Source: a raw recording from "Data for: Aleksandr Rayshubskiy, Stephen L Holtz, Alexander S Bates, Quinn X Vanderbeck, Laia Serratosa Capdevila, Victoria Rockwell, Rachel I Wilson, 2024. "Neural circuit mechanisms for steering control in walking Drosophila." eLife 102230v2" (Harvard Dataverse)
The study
The deposit holds 177 two-photon trials of 60.5 s from the central complex of living Drosophila, inferred to be tethered on a ball: four experimental and four control flies. Labels suggest GCaMP6f in E-PG compass neurons (60D05) and the ATP-gated channel P2X2 in P-EN1 neurons; controls lack the P-EN1 driver. All this is inferred.

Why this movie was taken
It is one of many repeated trials, not chosen for what it shows. Top: green is channel 1 (inferred GCaMP6f, brighter when calcium rises), magenta the red detector (source unknown). Bottom: green dF/F of the same field, black-red-yellow-white for 0 to 1.5; F is each pixel's 20th percentile. Inferred pump puffs at 5.9, 14.4, 27.4, 36.3, 42.5, 49.9 and 56.9 s; substance (presumably ATP), dose and site not recorded. 250 frames, 0.2421 s apart; each averages 3 volumes of 16 planes (nominal step 5 µm), so depths overlap. Smoothed, no motion correction: brain movement can change dF/F, and dim areas can be noisy. Neuropil not named (possibly the ellipsoid body, seen obliquely); scale and orientation unknown; walking not shown.

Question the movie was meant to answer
Does the calcium signal in the inferred E-PG neurons change over the trial, where in the field, and does any change relate to the puff times?

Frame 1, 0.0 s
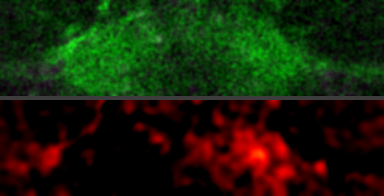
The E-PG compass neurons, presumably carrying GCaMP6f here, fill two broad lobes joined by dimmer neuropil, possibly the ellipsoid body seen obliquely; a bright strand, probably a neurite bundle, runs along the outer edge of one lobe. In other work, E-PG neurons tile the ellipsoid body in wedges and hold one local bump of activity that tracks heading, sustained by recurrent excitation and broad inhibition. E-PGs excite P-EN neurons in the protocerebral bridge, and P-ENs project back to the ellipsoid body with an offset, so that when the fly turns they push the bump around the ring. If P-EN1 cells carry P2X2, ATP puffs should open this cation channel, depolarise them and displace the bump; in a control fly they should not.

Now, about 6 s before the first puff, calcium is unevenly distributed. The lobe without the strand is raised above its own baseline, mostly by less than 0.5 dF/F with a slightly higher focus, while most of the strand-edged lobe sits near baseline despite its strong resting fluorescence. That asymmetry fits spontaneous activity, perhaps a bump in that lobe, but one uncorrected frame cannot exclude brain movement, which probably explains some of the small patches along the outer edges.

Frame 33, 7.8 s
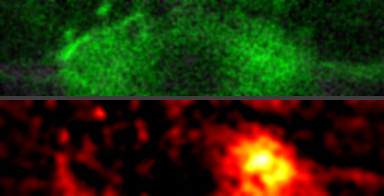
The E-PG population keeps its activity in the lobe without the strand, but the strength and position of that activity change. Before the first puff, calcium there flares to roughly 1 dF/F at 1.2 s, then falls below about 0.5 by 3.9 s, so this lobe can brighten without a puff. Just after the puff, the weak signal in the lobe's centre gives way to a strong focus at the end cut off by the field border, which climbs from about 0.5 at 6.1 s to about 1.4 at 6.3 s, within 0.4 s of the puff. By 7.8 s activity has spread back into the lobe's centre and peaks near 1.5 there, with the border end still raised, while the strand-edged lobe stays mostly near baseline.

The brain slides slightly at 7.8 s, which explains the small patches along the strand, but the centre was already brightening from 7.0 to 7.5 s with the strand still, so firing is the likelier cause. Probably neighbouring E-PG wedges were recruited while the first stayed active, which fits a bump that shifts and broadens. The timing suits P-EN1 drive, but one puff cannot separate that from a spontaneous turn.

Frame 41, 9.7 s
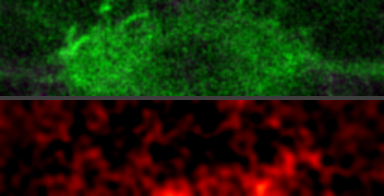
The E-PG neurons in the active lobe hold their calcium signal for almost two seconds and then lose it abruptly. After the peak near 1.5 dF/F at 7.8 s, the focus fluctuates between about 0.9 and 1.2 through 9.5 s without leaving the lobe, drawing slightly toward the end cut off by the field border. At 9.7 s nearly all of the lobe is below 0.5, with only weak patches along that border, some of them between the lobes. The strand-edged lobe shows no comparable rise yet, so a strong focus has not jumped there.

The final drop takes about one frame. The strand moves very little across it, so brain movement explains the loss poorly; E-PG firing in these wedges probably stopped sharply and calcium was cleared. The draw toward the border and the weak patches between the lobes suggest that the bump is sliding partly out of view, reversing its earlier course. No puff falls in this interval, so fading drive from the first puff or the fly's own turning could each explain the change.

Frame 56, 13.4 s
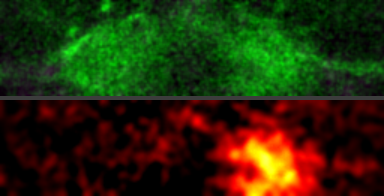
The E-PG activity travels out along the cut-off side of the neuropil, returns within half a second, and then strengthens again in the lobe without the strand. At 10.0 to 10.2 s a focus of roughly 0.9 dF/F sits on the field border beneath the inner part of the strand-edged lobe, reaching into the gap between the lobes. By 10.4 s it fades and the border end of the original lobe is active again, at about 0.8 to 1. That border activity flickers, weakest near 0.5 at 10.9 s, and builds from 12.3 s; by 13.4 s calcium spreads through much of the lobe at about 1.1.

This sequence supports the earlier idea that the bump slid partly out of view, since wedges along one path light up in turn. Raw fluorescence rises with the last surge while the strand stays nearly in place, so firing is likelier than movement. The surge comes 7.5 s after the first puff and 1 s before the second, so neither is likely to have triggered it; a turn or other intrinsic drive probably did.

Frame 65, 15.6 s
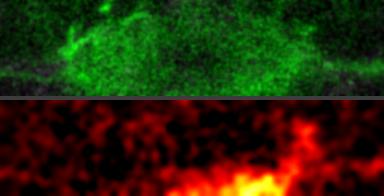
The E-PG signal shifts to the border end of its lobe around the second puff and surges there, then begins to subside. The lobe's centre holds about 1.1 to 1.2 dF/F until 13.6 s and is already weakening at 14.1 s. By 14.6 s, 0.2 s after the puff, the signal has concentrated at the border. It passes 1.5 at 14.8 and 15.1 s, then falls to a band of about 1.2 at 15.6 s, with a weaker extension between the lobes. The strand-edged lobe stays near baseline.

A strong border focus also followed the first puff, so P-EN1 drive pushing the bump toward those wedges is plausible. The outer edge of this lobe sharpens and neuropil brightens beneath the dark gap, which could look like tissue moving into focus. However, the strand does not shift and tissue away from the focus keeps its brightness, so calcium is the likelier cause, although a small change in depth cannot be excluded.

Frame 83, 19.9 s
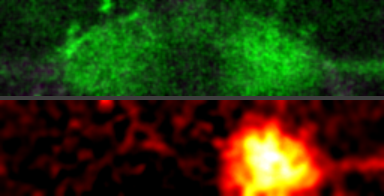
The E-PG neurons pass their activity along the cut-off side into the gap between the lobes, nearly lose it, and then bring it back from the border end of the usual lobe to its centre. At 15.8 s a focus of about 1 dF/F lies between the lobes while the border end of the usual lobe has fallen to about 0.2. By 16.3 s only a weak border band near 0.5 remains. A focus near 1 returns at the usual lobe's border end at 16.5 s and fluctuates there through 18.5 s. Calcium then climbs into the lobe by 19.2 s and fills its centre at about 1.5 by 19.9 s, while the strand-edged lobe stays near baseline.

The stepwise shift into the gap, 1.4 s after the second puff, fits a bump moving on as P-EN1 drive wanes, though a turn could do the same. Movement explains neither change well, because the strand barely shifts. The border-to-centre route also preceded the 13.4 s surge, which fits a bump re-entering these wedges. The last surge comes about 5 s after the puff, so a turn or other intrinsic drive is likelier than direct P-EN1 drive, though a delayed network rebound remains possible.

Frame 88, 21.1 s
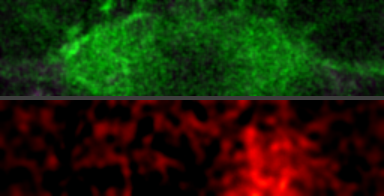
The E-PG neurons in the active lobe hold their high calcium briefly, then lose most of it. The centre stays near 1.5 dF/F through 20.2 s, drops to about 1.1 at 20.4 s and about 0.6 at 20.7 s, then levels off near 0.5. The signal fades mainly in place: no strong focus travels to the border or bridging neuropil, and the strand-edged lobe gains only weak, scattered patches.

Firing in these wedges probably fell sharply while calcium was cleared. Raw fluorescence dims in this lobe but not in its partner, so real calcium loss is likelier than movement, although the strand and side process change slightly and a small focus shift may contribute. The fall is similarly steep to the one at 9.7 s.

The bump may have weakened or jumped to wedges out of view. No puff falls within 5 s either side, so intrinsic drive is the likelier cause.

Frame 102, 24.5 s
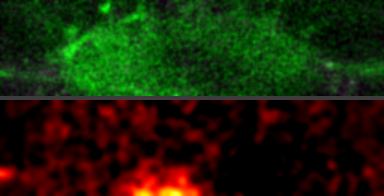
The E-PG activity leaves its usual lobe and moves along the cut-off side of the neuropil toward the strand-edged lobe. Calcium in the old lobe holds near 0.5 dF/F to 21.6 s, then fluctuates at the border end and rises to about 0.8 at 23.3 s. By 24.1 s that lobe is near baseline, while a band of about 0.7 lies between the lobes. At 24.5 s it has become a focus of about 1.1 reaching beneath the inner part of the strand-edged lobe.

Loss from one set of wedges as others light up fits a bump rotating along much the same path as at 10.2 s. It precedes the third puff by about 3 s, so a turn or other intrinsic drive is likelier than P-EN1 activation.

Neuropil brightens beneath the gap and side processes sharpen, as after the second puff, but the strand again stays almost in place, so movement is at most a small contributor.

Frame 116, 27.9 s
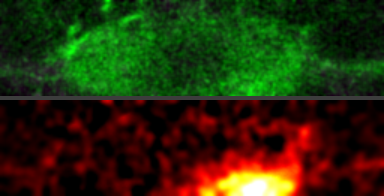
The E-PG neurons abruptly re-establish strong activity at the border end of their usual lobe, just after the third puff. Beforehand, the focus beneath the inner strand-edged lobe fluctuates around 0.8 to 1.1 dF/F through 26.2 s and fades to about 0.6 by 26.7 s, so its loss began before the puff. At 27.5 s, 0.1 s after it, only weak border signal remains; by 27.9 s the usual lobe exceeds 1.5.

No travelling focus is seen, so the bump probably jumped or moved partly out of view. Raw fluorescence rises mainly in this lobe while the strand stays nearly in place, so movement is unlikely to explain most of it, although a fine process at the outer edge brightens slightly.

A strong focus has now followed all three puffs within 0.7 s near the same place, this time starting from a different position. That strengthens the case for P-EN1 drive favouring particular wedges, but spontaneous surges elsewhere in the trial leave coincidence or a non-specific puff effect possible.

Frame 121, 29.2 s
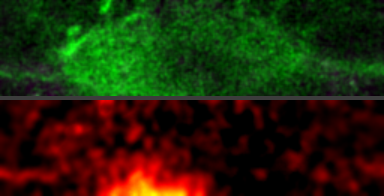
The E-PG population hands its activity from the usual lobe to wedges beneath the inner part of the strand-edged lobe. The focus that followed the third puff stays above 1.5 dF/F through 28.2 s, shrinks at 28.4 s and drops to about 0.7 at 28.7 s. A weak band near 0.6 lies between the lobes at 28.9 s, and by 29.2 s calcium reaches about 1.1 beneath the strand-edged lobe while the old wedges are near baseline.

Raw fluorescence falls in one lobe and rises at the other's border side with the strand nearly in place, so changing firing is likelier than movement. The intermediate band suggests a rapidly rotating bump, although fading and regrowth could look similar.

The new focus lies close to where activity sat before the puff. The intervening surge may therefore have been a brief P-EN1-driven displacement that the network then corrected, perhaps back towards the fly's heading. Without walking data, a pair of spontaneous turns fits equally well.

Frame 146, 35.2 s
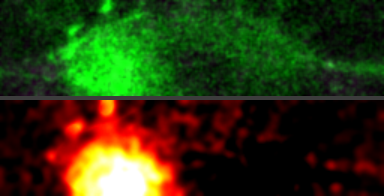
The E-PG neurons of the strand-edged lobe, mostly quiet until now, fire strongly in two episodes. Calcium beneath its inner part rises past 1.5 dF/F by 30.1 s and spreads along the cut-off edge, then falls below about 0.5 by 31.1 s and stays weak through 32.1 s, with no matching rise in the other lobe. It returns at the border by 33.3 s (about 0.8), passes 1.5 by 34.3 s and fills much of the lobe by 35.2 s.

Raw fluorescence brightens strongly there with the strand nearly in place, so firing is the likely cause. A bump that slipped out of view, then re-entered and moved into new wedges would fit, as would local weakening and recovery. Short processes outside the lobe brighten too, perhaps as neurites of the active cells, though small focus shifts may contribute.

This surge begins over 5 s after the third puff and precedes the fourth, so intrinsic drive is likelier than P-EN1 activation. The intervening collapse weakens the 29.2 s idea of a return to a stable heading.

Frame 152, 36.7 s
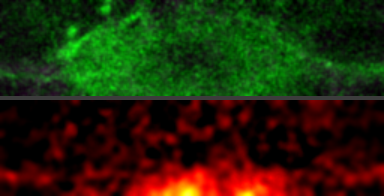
The E-PG neurons of the strand-edged lobe fall quiet before the fourth puff, and signal then appears along the cut-off side between the lobes just after it. Calcium drops in place from above 1.5 dF/F at 35.2 s to about 0.8 by 35.7 s, then more slowly to about 0.5 by 36.2 s. The raw signal dims with the strand nearly still, so firing probably fell while calcium was cleared. Because this began about 1 s before the puff at 36.3 s, the puff cannot have started it.

At 36.4 s weak border signal spreads toward the gap, and by 36.7 s two foci near 1 flank it, one beneath the inner part of the usual lobe, which had been silent. P-EN1 drive could have pushed the bump there. Neuropil closes beneath the gap and a faint band spans the whole border, even beyond the lobes, which may mean a slight change in depth. The strand does not shift, however, so firing is the likelier main cause.

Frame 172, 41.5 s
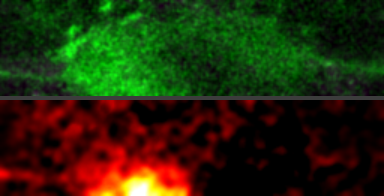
The E-PG neurons complete a strong response to the fourth puff at the border end of the usual lobe, stay quiet for over a second, then fire strongly first in one lobe and then in the other. At 36.9 s, 0.6 s after the puff, the focus at the usual lobe's border end has grown to about 1.4 dF/F, beside a second one beneath the gap; both persist at 37.2 s. They weaken at 37.4 s and are mostly below 0.5 by 38.4 s. Only a weak focus appears at 39.1 s, and no clear one remains at 39.8 s. Calcium reaches about 1.2 at the border end of the usual lobe at 40.8 s; by 41.1 s that lobe is silent and the inner strand-edged lobe has taken over, exceeding 1.5 by 41.5 s.

The fourth puff therefore resembles the first three, with a strong focus near the same place within 0.7 s although activity had been in the other lobe, which strengthens the case for P-EN1 drive. The later exchange also reflects firing, since raw fluorescence rises locally with the strand nearly still. A fast rotation, perhaps partly out of view, or a jump with inhibition silencing the old wedges would fit. It precedes the fifth puff by more than 1 s, so intrinsic drive is likelier.

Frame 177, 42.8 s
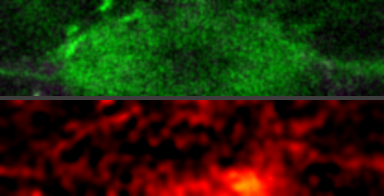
The E-PG neurons of the strand-edged lobe hold their activity for about half a second and then fall quiet, and the usual lobe fires again just after the fifth puff. Calcium spreads deeper into the strand-edged lobe while staying near 1.5 dF/F through 42.0 s, drops to about 1.1 by 42.3 s, and is mostly below 0.5 at 42.5 s, around the puff. By 42.8 s a focus near 1 sits at the border end of the usual lobe, with a weaker band reaching between the lobes.

The decline began before the puff, so the puff did not start it, though it could have hastened the final drop. Fading in one lobe, then onset in the other, closely resembles the third and fourth puffs. All five puffs have now been followed by a focus near this place within 0.7 s, three of them when activity had just been in the other lobe, which further supports P-EN1 drive. Spontaneous exchanges between the lobes still make coincidence possible.

Opposite raw changes in the two lobes favour firing, although paired bright and dark streaks along the strand show slight tissue movement.

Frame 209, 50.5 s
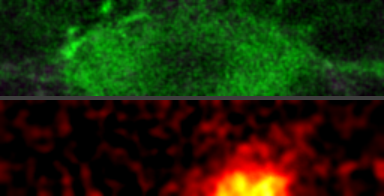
The E-PG neurons raise their post-puff activity to a strong peak, let it fade, stay mostly quiet for several seconds, then fire strongly at the border end of the usual lobe just after the sixth puff. The focus that began at 42.8 s exceeds 1.5 dF/F from 43.0 to 43.5 s, is still near 0.9 at 44.0 s and falls below about 0.5 by 45.4 s. A weak border band at 46.7 s is gone by 47.9 s. From about 48.7 s the centre of the usual lobe is faintly raised, and it remains so at 50.1 s; then its border end lights up, reaching about 0.8 at 50.3 s and 1.2 at 50.5 s, 0.6 s after the puff.

Raw fluorescence rises locally while the gap stays open and the strand shifts little, so firing is the likelier cause. All six puffs have now been followed by a focus near this place within 0.7 s, strengthening the case that P-EN1 drive favours these wedges. The border surge appears only after the puff, so an earlier onset is unlikely, although a chance re-entry of the bump remains possible.

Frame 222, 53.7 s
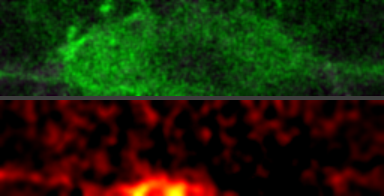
The E-PG neurons quickly lose the activity that followed the sixth puff, then shift weaker activity from the usual lobe along the cut-off side toward the strand-edged lobe. The focus falls in place from about 1.2 dF/F at 50.5 s to about 0.8 at 51.0 s, and only patchy signal below about 0.5 remains at 51.5 s. A weak focus returns at the inner border end of the usual lobe by 52.7 s. By 53.2 s the signal lies between the lobes, and by 53.7 s it reaches about 1.2 from the gap to the inner strand-edged lobe, while the usual lobe is near baseline.

This stepwise shift fits a rotating bump, as at 24.5 s. It begins over 2 s after the puff, so a turn or other intrinsic drive is likelier than direct P-EN1 drive, though slow network recovery is possible. Neuropil closes beneath the gap and a side process beyond the strand-edged lobe brightens, as in earlier shifts along this side. The strand stays in place, so these probably follow the active cells rather than tissue movement.

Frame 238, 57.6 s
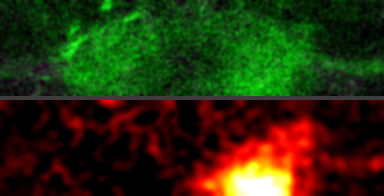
The E-PG neurons lose their activity between the lobes, stay weakly active for about 2 s, then fire strongly in the usual lobe just after the seventh puff. The focus of about 1.2 dF/F at 53.7 s is down to a small spot by 54.4 s. Weak signal then appears at the border end of the usual lobe, reaching about 0.8 at 55.6 s and fading by 56.4 s. At 56.9 s, around the puff, this lobe is nearly quiet; by 57.6 s it exceeds 1.5 at the border, and weaker signal spreads to its outer edge.

Raw fluorescence rises in this lobe alone while the strand and gap barely change, so firing is the likely cause. All seven puffs have now been followed by a focus near here within 0.7 s. In other work, ATP stimulation of P2X2-expressing P-ENs in one bridge glomerulus moved the E-PG bump to a predictable position. P-EN1 drive is therefore the likeliest explanation, although this lobe also surges without puffs, and only controls could exclude a non-specific puff effect.

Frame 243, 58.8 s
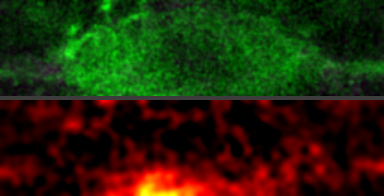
The E-PG neurons hold their post-puff activity in the usual lobe for about another half second, then pass weaker activity along the cut-off side toward the strand-edged lobe. Calcium at the border end stays above 1.5 dF/F through 58.1 s and drops to about 1.2 at 58.3 s, as weak signal spreads toward the gap. Two foci near 0.9 flank the gap at 58.6 s; by 58.8 s one of about 1.2 lies from the gap to the inner strand-edged lobe, while the old wedges have fallen to about 0.3.

This stepwise transfer fits a rotating bump, or one site fading as another grows. Opposite raw changes in the lobes favour firing. The strand changes shape a little, so a slight focus shift may contribute.

The handover comes 1.9 s after the puff, much as after the second and third puffs, so waning P-EN1 drive is possible. Activity last sat in the usual lobe beforehand, however, so this does not support a return to the pre-puff position; a turn could also explain it.

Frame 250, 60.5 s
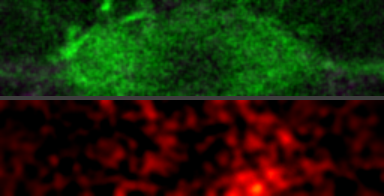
The E-PG neurons hand their activity back from the inner strand-edged lobe to the border end of the usual lobe. Calcium beneath the strand-edged lobe holds near 1.2 to 1.4 dF/F through 59.5 s, while the usual lobe is almost silent, then drops to about 0.8 by 59.8 s. At 60.0 s both sites are weak. By 60.3 s the usual lobe's border end reaches about 1, easing to about 0.8 at 60.5 s.

Raw fluorescence falls on one side and rises on the other while the strand changes little after 59.3 s, so firing is the likelier cause, although the gap reopens and a focus shift may contribute. No focus crosses the gap, so fading and regrowth, or a bump passing partly out of view, fit better than smooth visible rotation.

This return comes over 3 s after the last puff, so direct P-EN1 drive is unlikely. These wedges thus activate with and without puffs. Surges after all seven puffs make a link likely, but controls and walking data are needed to show that P-EN1 causes it.

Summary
E-PG compass neurons, inferred to carry GCaMP6f, are known from other work to hold one local activity bump that P-EN neurons rotate during turns (PMC5440168). Here, strong calcium usually occupied one part of the visible neuropil at a time, with weak or quiet spells between. Activity began in the lobe without the strand (the usual lobe), flared there without a puff at 1.2, 13.4 and 19.9 s, and travelled toward the strand-edged lobe at 24.5 s. The third puff was followed by a surge at the usual lobe's border end (27.9 s), then a handover to the strand-edged lobe (29.2 s), which fired again near 35 and 41.5 s. Foci in the usual lobe also followed the fourth to seventh puffs. Activity crossed once more at 58.8 s and returned, weaker, by 60.3 to 60.5 s. Stepwise shifts fit a rotating bump; other exchanges looked like jumps, or a bump passing partly out of view.

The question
Yes for change and timing; the cause is not shown. E-PG calcium clearly changes over the trial and shifts between the two lobes, often along their cut-off border: compare 19.9 s (usual lobe), 29.2 s (beneath the strand-edged lobe) and 50.5 s (usual lobe's border end). Raw fluorescence changes locally and the strand stays almost still after most puffs, so movement alone is an unlikely cause. A strong focus at the usual lobe's border end followed all seven puffs within 0.7 s (6.3, 14.8, 27.9, 36.9, 42.8, 50.5 and 57.6 s), wherever activity sat before. Shifting the puff times around the trial gave as large a mean rise there in under 1% of cases. Single trials from three other experimental flies also changed at their puffs, whereas one control trial with seven puffs showed no puff-locked rise. This supports P-EN1 drive, although the same wedges also fire without puffs (19.9 and 60.5 s), and one dimmer control cannot settle it. Walking data and many trials are needed.

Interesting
1. Fine processes beside the lobes brighten with their neighbour: beyond the usual lobe at 19.9 s and beyond the strand-edged lobe at 29.2 s. They may be neurites of the active E-PGs. Confidence is moderate: the processes on the two sides brighten independently of each other, which a shared focus shift explains poorly, though scattered light remains possible. Motion-corrected imaging, a stable second label and single-cell tracing would test this.

2. The usual lobe's signal falls from about 1.5 to 0.6 dF/F between 20.2 and 20.7 s, largely in place. Network inhibition may abruptly silence these wedges while calcium clears. The fall is fairly certain, the mechanism a guess. Voltage imaging, or silencing ring neurons, could test it.

3. Activity moved along the cut-off side 1.4 to 1.9 s after the second, third and seventh puffs, as the post-puff focus faded; it stopped between the lobes after the second and reached the inner strand-edged lobe after the others. This could be network rebound, waning drive or turning. Confidence is low, since the fifth puff had no such handover and similar shifts occur unprompted (24.5 s). Imaging the whole ring with walking recorded, varying ATP dose, would separate these.

